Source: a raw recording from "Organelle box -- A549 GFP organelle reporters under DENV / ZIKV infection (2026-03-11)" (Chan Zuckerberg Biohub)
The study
Live A549 human lung adenocarcinoma cells, each well carrying one GFP-tagged organelle marker, were imaged in 3D every 6 h on a spinning-disk confocal. Conditions were two uninfected replicate wells, Dengue virus and Zika virus. Filming began a few hours after virus was added to the infected wells; the dose is not given.

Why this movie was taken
It is one uninfected control field (well A3) from a collection allowing organelle markers to be compared with and without infection; it was not selected for any event. Left panel: GFP-tagged PNPLA2, a marker for lipid droplets, as a maximum projection that may not span the cells' whole depth. Right panel: label-free phase of the same field, one plane. Four frames, at 0, 6, 12 and 18 h after the first; 0.353 µm per pixel. Fluorescence is reduced in size, with fixed contrast and gamma 0.7, and the brightest parts can saturate. There is no correction for bleaching, drift or focus. Cells can move, divide or detach unseen between frames. Fields of one well may overlap and are not independent replicates.

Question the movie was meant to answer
In uninfected cells, do the PNPLA2-GFP signal and its distribution, and cell number, shape and position, change or stay the same over 18 h?

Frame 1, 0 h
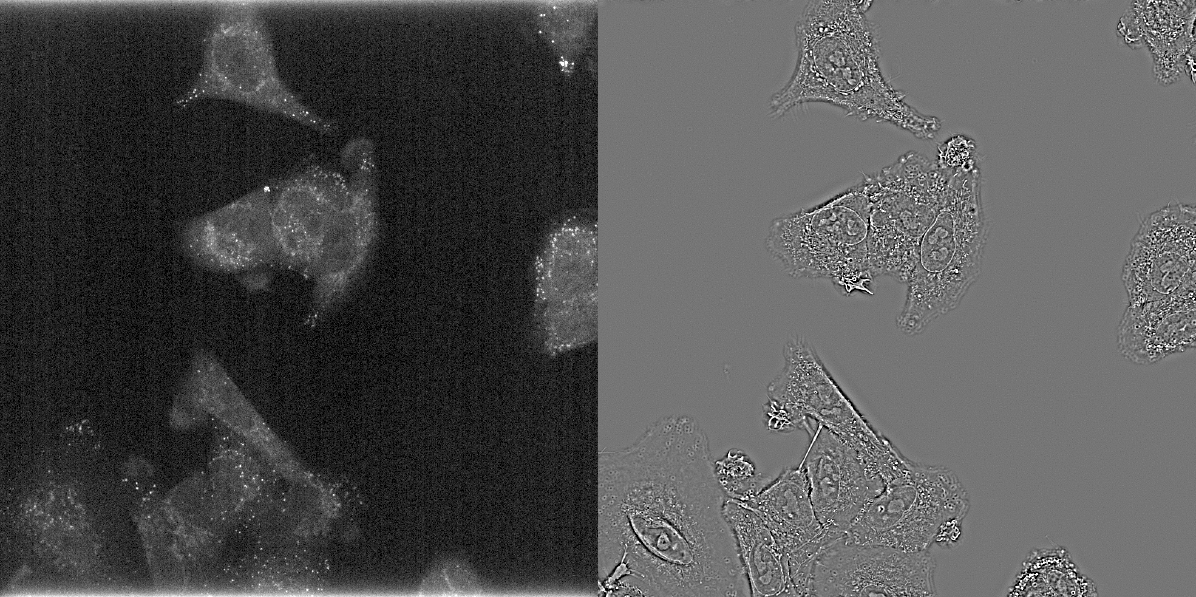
These A549 cells are lung adenocarcinoma cells that store surplus fatty acids as triglyceride in lipid droplets. PNPLA2, also called ATGL, is the lipase that starts breaking that store down. In other work, it reaches droplets from the ER and early secretory pathway (PMC3138737), is activated by ABHD5 and restrained by G0S2, and releases fatty acids for oxidation, membranes and signalling. The GFP therefore reports where the lipase is; it measures neither stored fat nor lipase activity. Dengue is known to draw on droplets (PMC3185800), so this uninfected field shows how much the lipase pattern and the cells vary on their own.

At the start, the lipase is split between a dim, diffuse or reticular pool, with a faint rim around some nuclei, and many small puncta, probably droplets carrying PNPLA2. The puncta gather around nuclei, along cell margins and in the tips of tapering extensions, and their abundance differs between neighbours. A few larger bright spots could be droplet clusters or other aggregates.

The culture is sparse: about 16 spread cells, covering roughly a third of the field, form small contacting islands with open substrate between them. Most have flat, interphase-looking nuclei with distinct nucleoli, and none is clearly in mitosis. The rough, folded bodies at island edges hold dim, diffuse PNPLA2 and no visible nucleus, and adjoin the cells beside them; they are more likely ruffling or retracting cell edges than dying cells.

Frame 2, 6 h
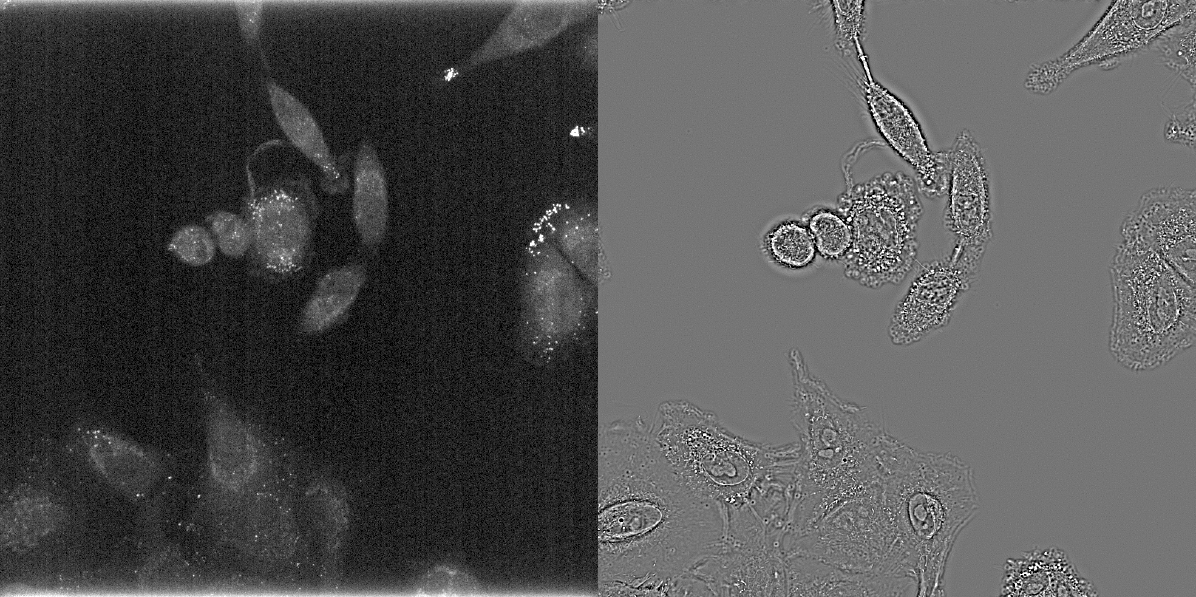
These uninfected cells are proliferating as well as moving. The upper cell is replaced by two narrow cells joined by a straight strand about 16 µm long with a small ring-like swelling midway. That is the form of a late cytokinetic bridge with its midbody, so these are probably sisters. In the middle island, the left cell's place is taken by two small, similar rounded cells side by side, about 15 µm across, and the right cell's by two slender cells on a shorter strand. These too fit daughters that have recently divided and are re-spreading. No mitosis was caught, and without a visible midbody these two pairs could still owe something to migration.

PNPLA2 is mostly diffuse in the slender cells, with few puncta, while the spread cell between the pairs has gathered its puncta into two caps on opposite sides of the nucleus. Microtubule transport could do this. The largest bright clusters stay with the right-hand cells, along one margin and in a tapering tip. The tip probably belongs to the cell whose tip already held a cluster at 0 h, so it is more an extension of that cell than a new pattern. In the lower island the puncta are about a third less dense and the diffuse signal is also dimmer, though flattening, focus or cell exchange may contribute. The lipase pattern thus varies widely without virus.

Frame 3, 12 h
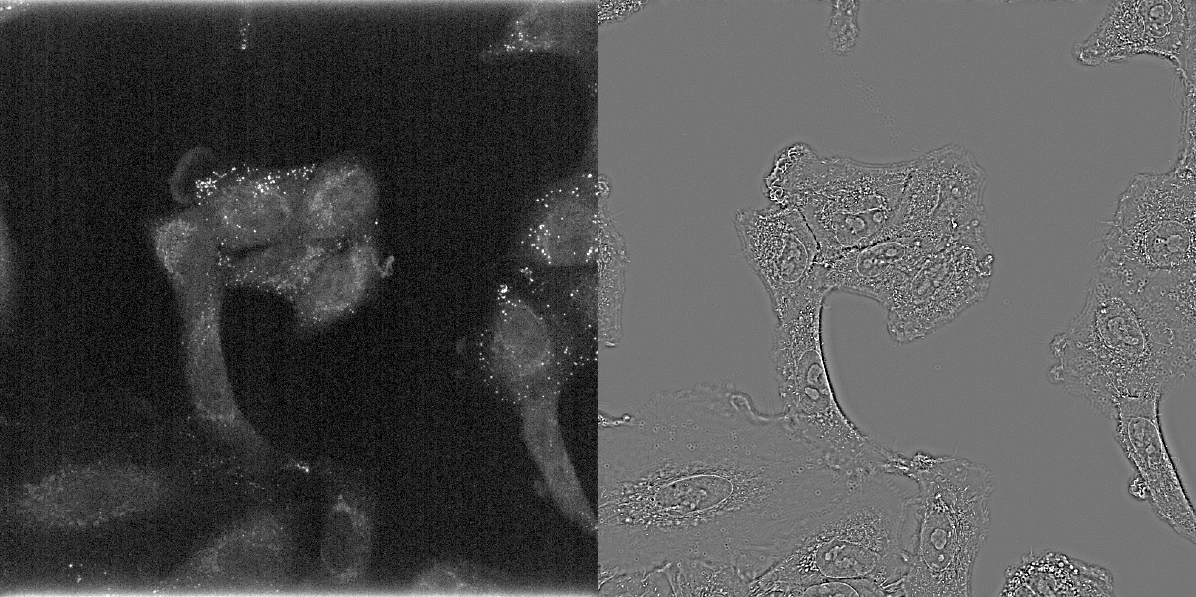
The uninfected cells have re-spread and rejoined, so the dispersal at 6 h was temporary. The small rounded and slender cells are gone. Five flat cells with clear nuclei and nucleoli now form the middle group, the number expected if the punctate cell was joined by the two rounded and two slender cells. Re-spreading of recently divided daughters would explain this, although individual identities are uncertain across the gap. The upper sisters have separated: a faint trail of residue marks where one lay, and only a narrow process remains at the field edge.

A sixth, elongated cell links this group to the lower island. It probably comes from that island, where at 6 h a cell with the same two stacked nucleoli was already extending a process toward the group; its nucleus would have moved about 22 µm. Its concave free edge suggests tension between adhesions. The right-hand cells also link into a chain.

The punctate cell, probably the one with two PNPLA2 caps, now concentrates its puncta along its free margin and near a ruffled corner, with few along cell contacts. Droplets may have been repositioned as it repolarised. Its neighbours carry finer puncta over a reticular, perinuclear pool, where slender cells looked mostly diffuse; recruitment to droplets is possible, but flattening also makes puncta easier to resolve. The broad lower-island cells remain dim and puncta-poor.

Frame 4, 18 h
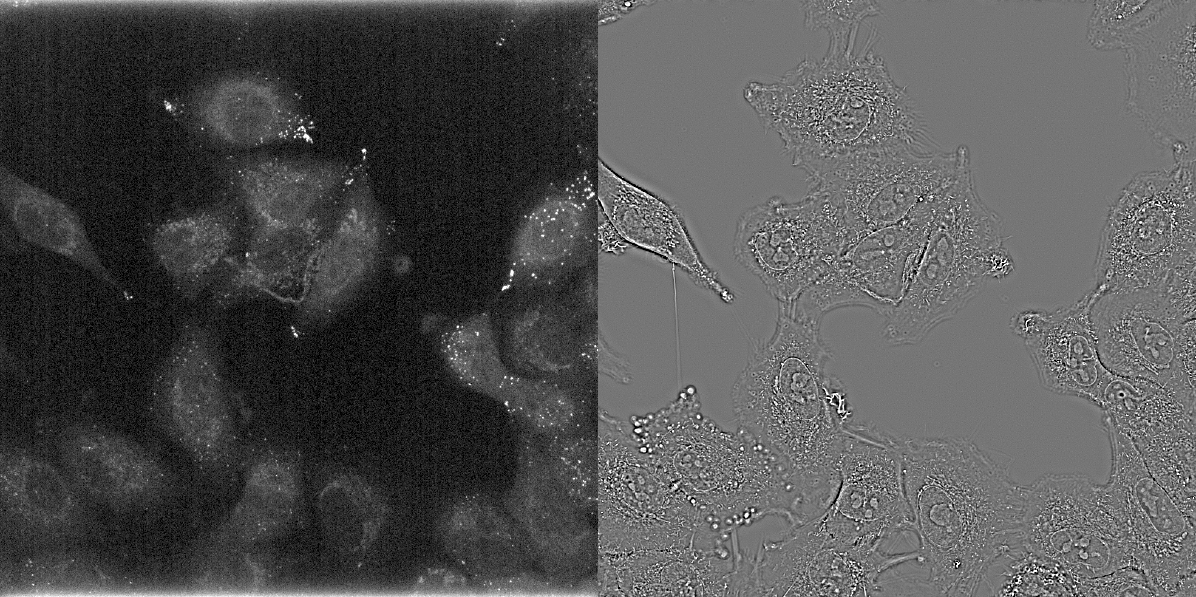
The uninfected culture keeps filling in while its cells stay motile. Cells now cover about 60% of the field, up from just under half at 12 h. On the right, added and spread cells have thickened the chain and joined it to the lower island, enclosing the remaining gap. The punctate cell has probably crawled away from the middle group, as a cell with matching bright puncta now sits just beyond it, fringed with thin fibres, and four of the five cells remain packed together. Some fibres run to a cell at the upper field edge, however, so a returning upper daughter is an alternative. The former bridging cell has shortened and spread. A spindle-shaped cell now extends in from the side, joined by a fine tether to the lower island. There, two nuclei occupy roughly the broad cell's place; division is possible, but so is immigration. Round, beaded swellings about 2 µm across dot this cell's edges and thin lamella; they suggest retraction, though vacuoles, large droplets or early damage cannot be excluded.

In the probable migrant, PNPLA2 puncta again form two opposite clusters, now out at its corners, so droplets may follow changing polarity. Bright puncta also occupy narrow tips of the remaining group. A continuous PNPLA2 line follows a sharp cell contact, more likely folded or overlapping cytoplasm than droplets. Most other cells stay diffuse or finely punctate, and puncta per cell area are unchanged since 12 h, without a shared shift in PNPLA2 pattern.

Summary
A549 cells keep surplus fatty acids as triglyceride in lipid droplets, and PNPLA2 (ATGL) starts their breakdown. In other work, the lipase reaches droplets from ER-linked membranes (PMC3138737) under control of ABHD5 and G0S2. PNPLA2-GFP shows where the lipase is, not how active it is. At 0 h, it was split between a diffuse or reticular pool and puncta, probably droplets, in small islands of spread cells. By 6 h, three cells had been replaced by pairs, one still joined by a strand with a midbody-like swelling; slender cells were mostly diffuse, while a spread neighbour held two opposite caps of puncta. By 12 h, five flat cells had rejoined, a lower-island cell had probably moved up to bridge to them, and the punctate cell, probably the same one, carried its puncta along its free edge. By 18 h, it had probably crawled away with clusters at opposite corners, while cells on the right filled in and met the lower island. Droplet-associated lipase may be repositioned as cells divide, spread and repolarise.

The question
Largely answered for this field. Cell number, shape and position clearly changed: visible cells rose from about 16 to 25 between 0 and 18 h, and cell cover from about 35% to 61%, with the largest gain on the right. Rounding and thinning at 6 h gave way to spread cells at 12 h. The midbody-like bridge makes at least one division likely, but division and immigration cannot be apportioned because no mitosis was caught. PNPLA2 distribution changed within cells without a shared shift. Puncta fell from about 50 to 36 per 1000 µm² of cell area by 6 h, then stayed near 40, and puncta held a steady 8–10% of the signal. The lower island lost the most puncta, from about 50 to 29 per 1000 µm². Mean signal per cell area fell about a quarter by 6 h and then stayed roughly level, while total signal rose as cells filled the field. Flattening, focus, bleaching and cell exchange could explain the fall. Three other uninfected fields also gained cover, with puncta density changing only by about 15% or less, so stability is the more general pattern; fields of one well are not independent.

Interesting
First, puncta in the probable migrant form opposite caps at 6 h, line a free edge at 12 h and occupy corners at 18 h. Droplets may follow microtubule polarity, as in other cells where they disperse along microtubules during starvation (PMC4446796), perhaps supplying fatty acids near protrusions. I am moderately confident of the pattern, less of the cell's identity. Imaging every few minutes with a neutral-lipid dye, with and without nocodazole, would test transport.

Second, neighbours differ strongly, and right-hand cells contain the brightest puncta at almost every time point. This could be a heritable metabolic state or uneven reporter expression. I am fairly sure of the difference, unsure of its cause. Lineage tracking with lipid dye and endogenous PNPLA2 staining would separate them.

Third, at 18 h one lower-island cell has round, beaded swellings about 2 µm across on its edges and lamella, with at most faint PNPLA2. Retraction, vacuoles, large droplets poor in lipase or early damage could produce them; my confidence is low. Faster imaging with membrane, neutral-lipid, annexin V and viability dyes would distinguish these.

